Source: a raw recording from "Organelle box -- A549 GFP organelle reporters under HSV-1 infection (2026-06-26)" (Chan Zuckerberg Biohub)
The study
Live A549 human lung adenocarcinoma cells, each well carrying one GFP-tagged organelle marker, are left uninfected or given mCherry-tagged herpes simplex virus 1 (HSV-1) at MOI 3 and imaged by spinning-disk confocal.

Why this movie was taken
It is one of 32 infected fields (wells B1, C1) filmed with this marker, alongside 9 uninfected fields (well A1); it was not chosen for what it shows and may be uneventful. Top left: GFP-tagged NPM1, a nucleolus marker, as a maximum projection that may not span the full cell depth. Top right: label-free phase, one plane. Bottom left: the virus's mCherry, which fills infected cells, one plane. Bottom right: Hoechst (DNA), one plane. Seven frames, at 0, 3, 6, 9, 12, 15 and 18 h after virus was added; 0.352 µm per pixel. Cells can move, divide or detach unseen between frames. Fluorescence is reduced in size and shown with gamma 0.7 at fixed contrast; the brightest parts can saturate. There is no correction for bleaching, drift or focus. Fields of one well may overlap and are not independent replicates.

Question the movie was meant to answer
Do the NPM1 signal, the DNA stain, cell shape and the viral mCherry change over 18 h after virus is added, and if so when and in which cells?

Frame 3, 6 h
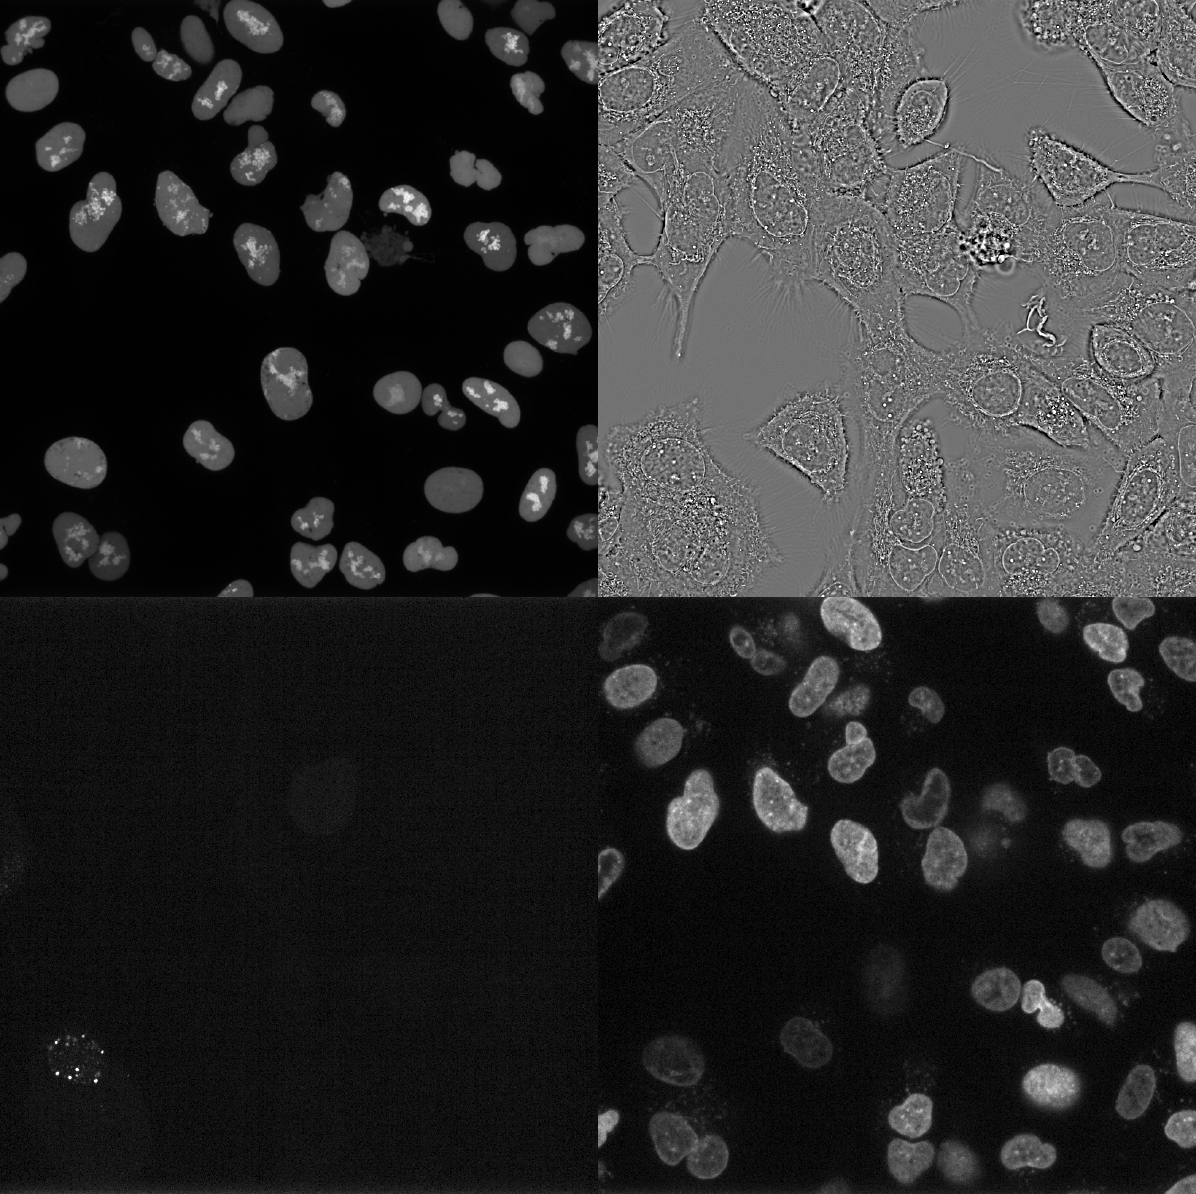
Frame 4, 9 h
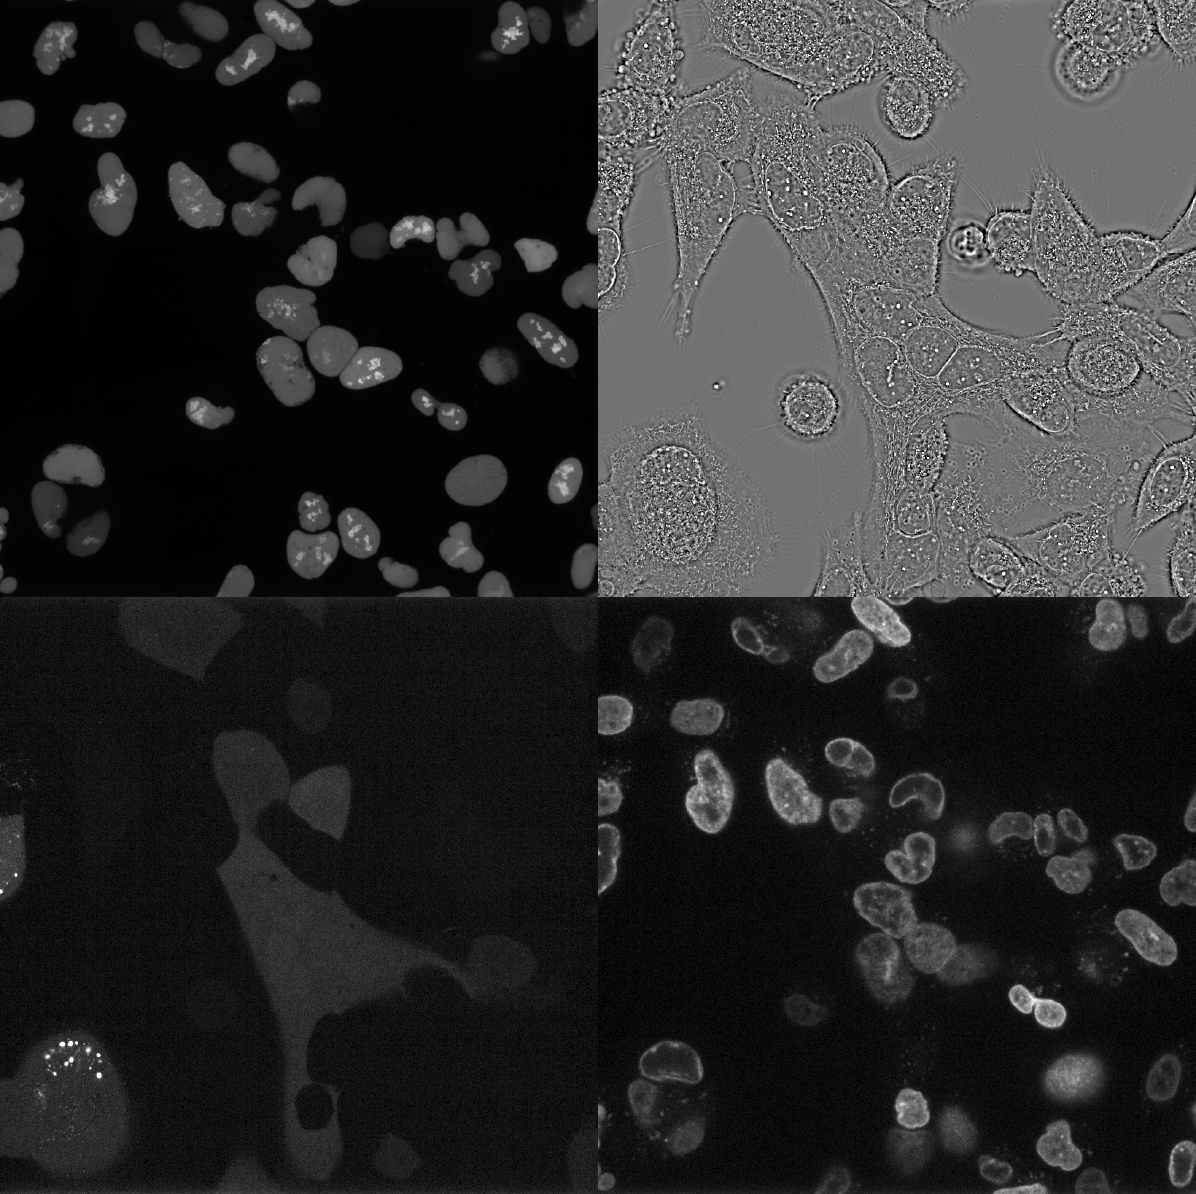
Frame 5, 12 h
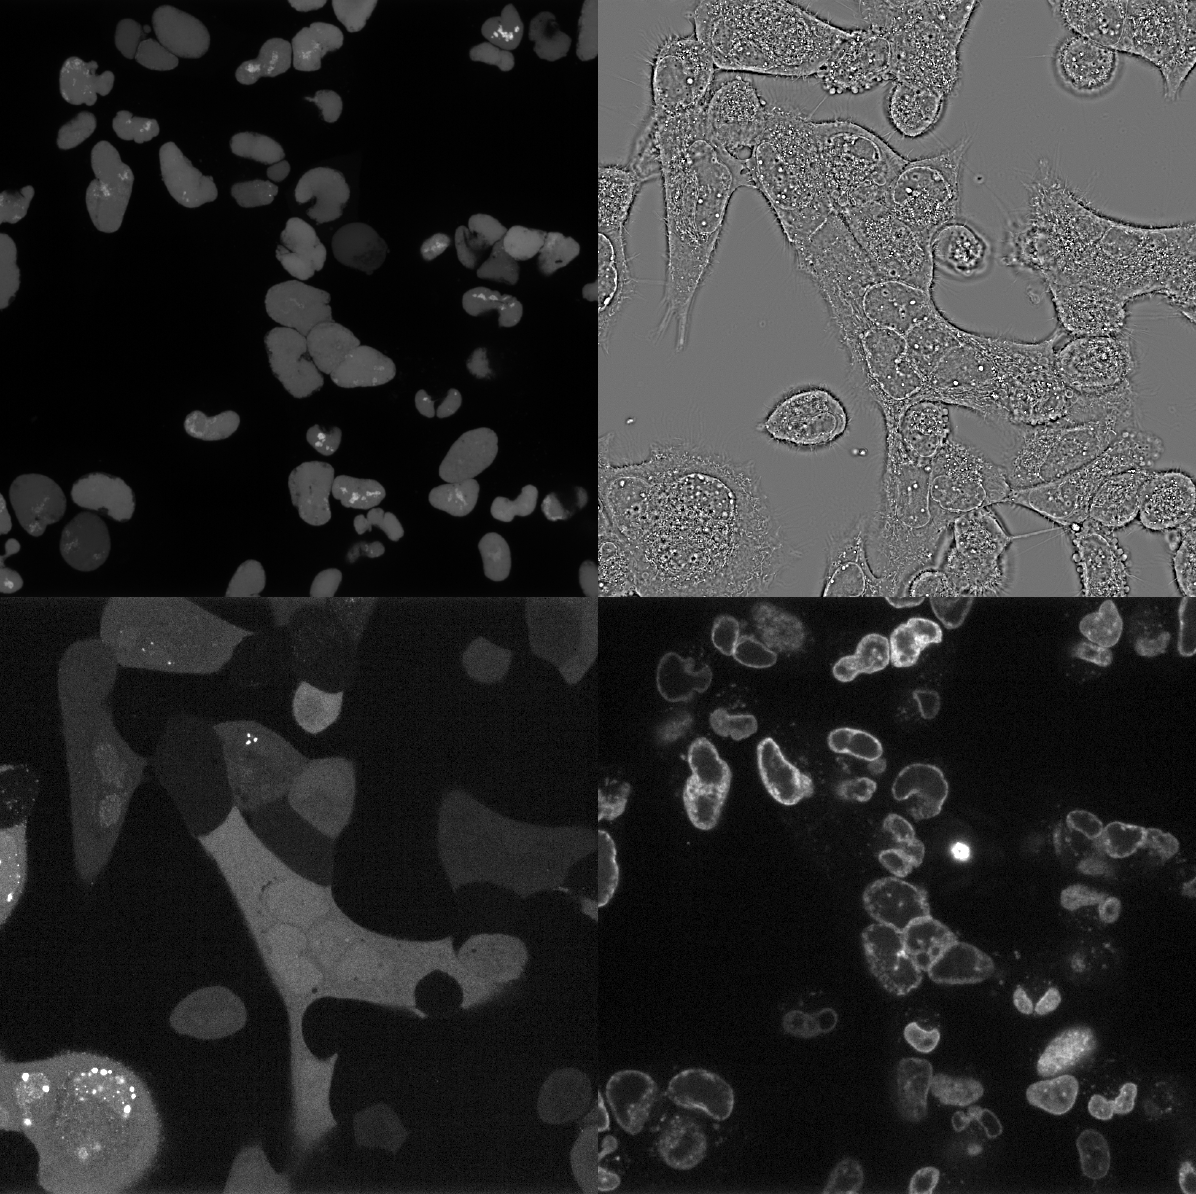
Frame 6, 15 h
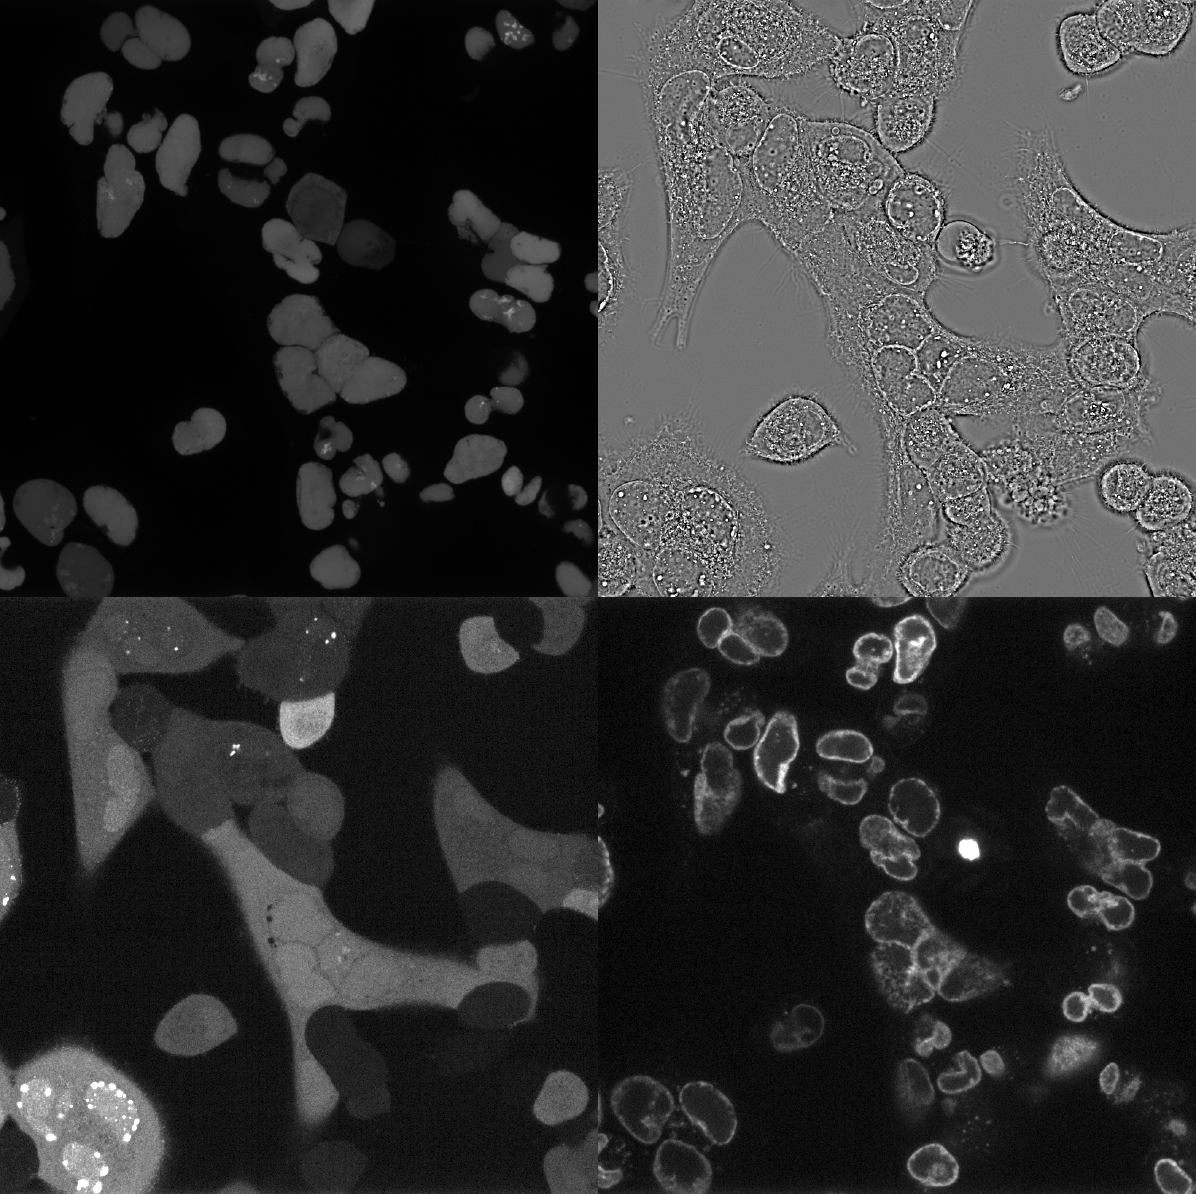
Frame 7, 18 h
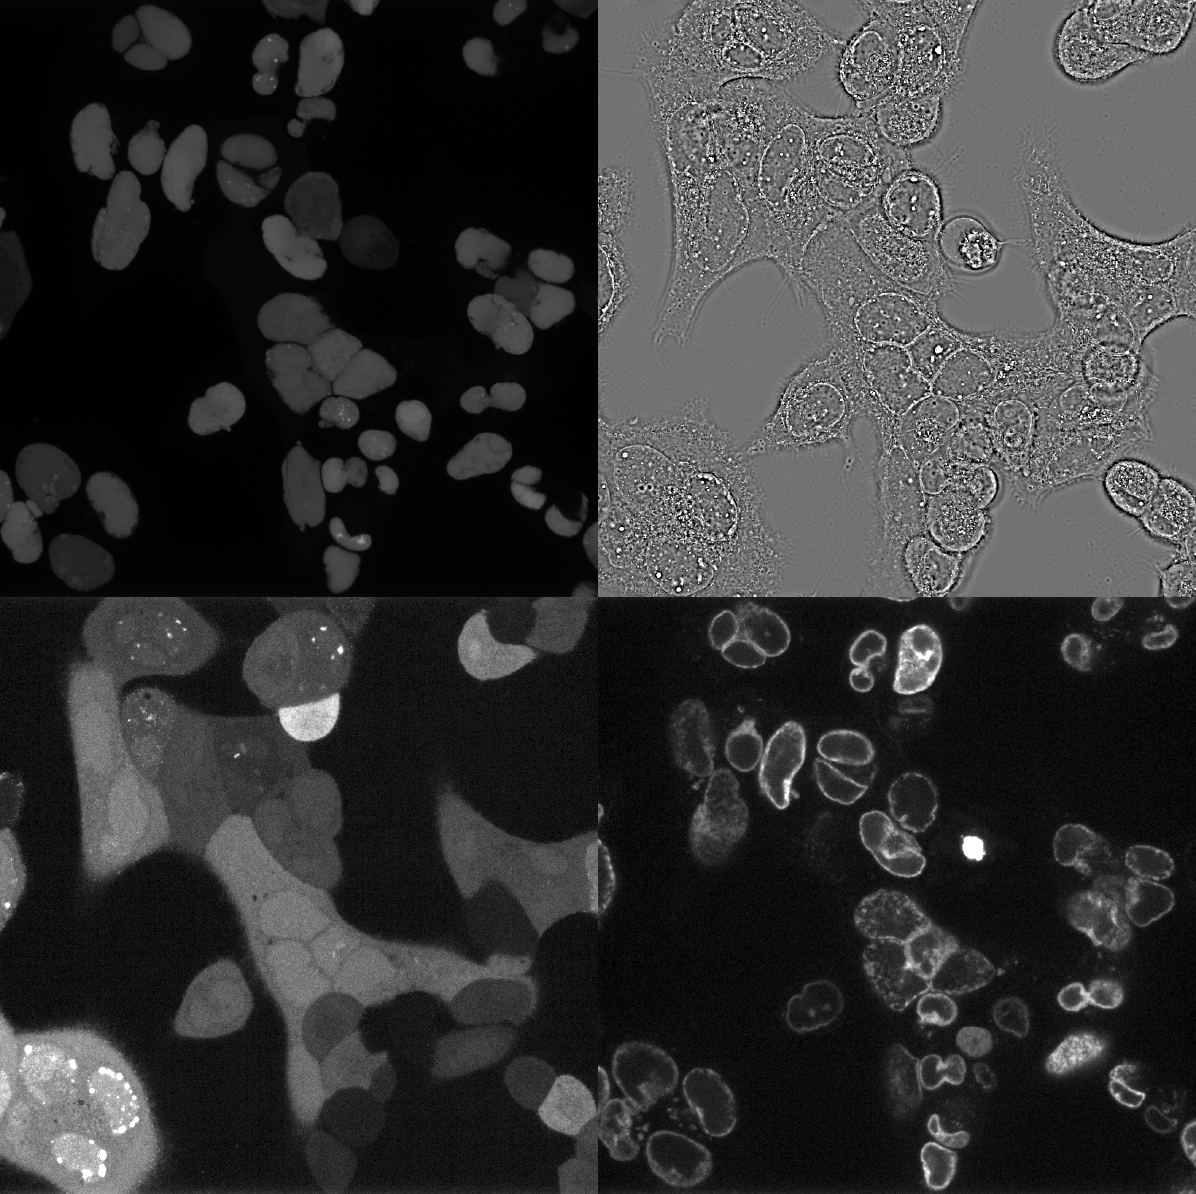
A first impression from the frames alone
MCherry foci appear in one nucleus first, then in all three, and finally crowd the nuclear edges. Frames: foci lie over one nucleus at 6 h when diffuse reporter is faint, faintly over a second at 9 h, over all three by 12 h, and brighten along nuclear edges by 18 h. The background describes mCherry as filling cells and does not explain foci. The central body is equally remodelled yet almost focus-free. Inference: they may be capsid assembly or egress sites, tagged-protein aggregates, or a cargo trapped at the rim-bound chromatin. The spread between nuclei suggests a shared supply of protein or genomes.

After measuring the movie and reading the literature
Viral red foci appear nucleus by nucleus
In one herpes-infected body with three nuclei, bright red viral specks were seen first in the nucleus of a cell that had probably just fused with its neighbour and only hours later in the other two; the specks resemble known clumps of labelled viral capsid protein, but what they are and what sets their order are untested.

What cannot be tested comes first: the mCherry construct is unnamed, there is no replication marker or mCherry z-stack, and frames are three hours apart. The identity of the foci, and the cause of their order, are therefore inferred.

The foci are real. At 6 h all 13 strong foci of the field sit over one nucleus of the lower-left body, while the other two nuclei have none and are equally sharp. The second nucleus is bright at 12 h and the third by 15 h; the third was less sharp at 9 h, so its onset is uncertain. Foci occur in 3 of 3 other infected movies and 0 of 2 uninfected. They are nuclear more often than area predicts and match phase-bright bodies when a shift of up to 3 pixels is allowed.

The body was not one cell at the start. The first nucleus, bright in NPM1-GFP and weak in Hoechst, lies in a separately outlined cell at 3 h and shares a faintly red body with the other two at 6 h. I infer fusion; it is unseen.

The stagger can then be read as nuclei at different stages. At 12 h mCherry beside the three nuclei is equal, yet saturated focus pixels number 130, 86 and 0, so the shared reporter pool does not set the order. One body in field_B_1_9 looks similar, with 10 foci in one nucleus and 0 in its neighbour at 9 h, then foci in several at 12 h.

Other measurements speak against a tight stage link. The first nucleus has foci before its chromatin moves to the rim. In a field_C_1_6 body the most marginated nuclei have one focus each and a less marginated one has five. Across nuclei, foci do not track margination. Only evenness of NPM1-GFP does, from 12 h. Edge crowding was not confirmed, and brightening is hidden by saturation.

Could the processing make this? Fixed contrast, gamma and saturation cannot create foci in infected wells only. NPM1-GFP is a maximum projection while mCherry is one plane, so depth within the nucleus is uncertain and some foci may be missed; a missed plane could shift onset times.

Nearest paper opened: Nagel and colleagues, on nuclear aggregates of fluorescent VP26. Free mCherry aggregation and a mixed stock remain possible. Left as possibly new is the comparison of nuclei within one fused cell, from one tracked body. Knowing the construct, and filming every few minutes with an ICP8 marker, would settle it.

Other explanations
1) Free mCherry aggregating when abundant (about 20%). For: focus-bearing nuclei have more diffuse mCherry (12 h 255 vs 127, 15 h 341 vs 181, both p=0.003). Against: N1 has saturated foci at 6 h when diffuse signal is near background; the bright central body is nearly focus-free.
2) Mixed stock, some genomes with a capsid-type tag and some a free reporter (about 15%). For: focus-rich and focus-free cells coexist. Against: nothing in the record; stage differences look alike.
3) True capsid assembly sites rather than dead-end aggregates: not separable here.
4) Cytoplasmic bodies over the nucleus (about 5% at 6 h): all 13 fall within one nucleus; later foci include cytoplasmic ones. No mCherry z-stack.
5) Order set by focal plane (about 10% for N3 at 9 h, low at 6 h): sharpness equal at 6 h.
6) Order set by virus or genomes spreading between nuclei after fusion, or by chance timing of separate inoculum at MOI 3: not separable, and compatible with the nuclear-stage reading. A shared protein pool as the limiting factor is disfavoured by equal cytoplasmic mCherry at 12 h.

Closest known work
Nearest: PMC3432071 (Nagel 2012; opened). Fluorescent VP26 HSV-1 makes nuclear aggregates whose extent depends on tag, cell type and progress of infection; wild-type and mRFP-VP26 virus make them later; many lack capsids; it found GFP-VP26 aggregates are not replication compartments. Cites assemblons from 6 h. Same: large nuclear foci from 6-9 h. Differs: fixed Vero/RPE cells, no cytoplasmic fill; passages read do not compare nuclei in one fused cell. Left as possibly new: only that comparison.
PMC8673650 (opened): live HSV-1 VP26-mCherry with Hoechst, capsids in chromatin-empty regions. Differs: capsid tracking, not aggregates or fused cells.
PMC3116869 (opened): pseudorabies VP26-mRFP marks nuclei, a free reporter fills cytoplasm; analogy only.
PMC13556964 (abstract only): HSV-1 syncytia are known.
PMC12262588 (abstract only): HSV-1 fluidises the nucleus and enables condensates.
No paper found on nucleus-by-nucleus onset in an HSV-1 fused cell; the search covers open titles and abstracts only.

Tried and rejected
Edge crowding: not supported in GFP or Hoechst masks (Hoechst masks of N1, N2 failed late). NPM1 or Hoechst exclusion at foci: no consistent difference. Unshifted phase test null in the lower-left body (3.2, se 3.2), positive only with a small shift allowed. Foci against Hoechst margination: no population link (p 0.92, 0.87, 0.67, 0.56), and a field_C_1_6 body runs against it. N3's 12 h mCherry is higher where Hoechst is weak (Spearman -0.43), but pixels are not independent, this is one nucleus, and Nagel's GFP-VP26 aggregates were not replication compartments. Nucleus splitting by watershed in a check is imperfect, its last lines were cut off, and the field_B_1_7 body was not read.

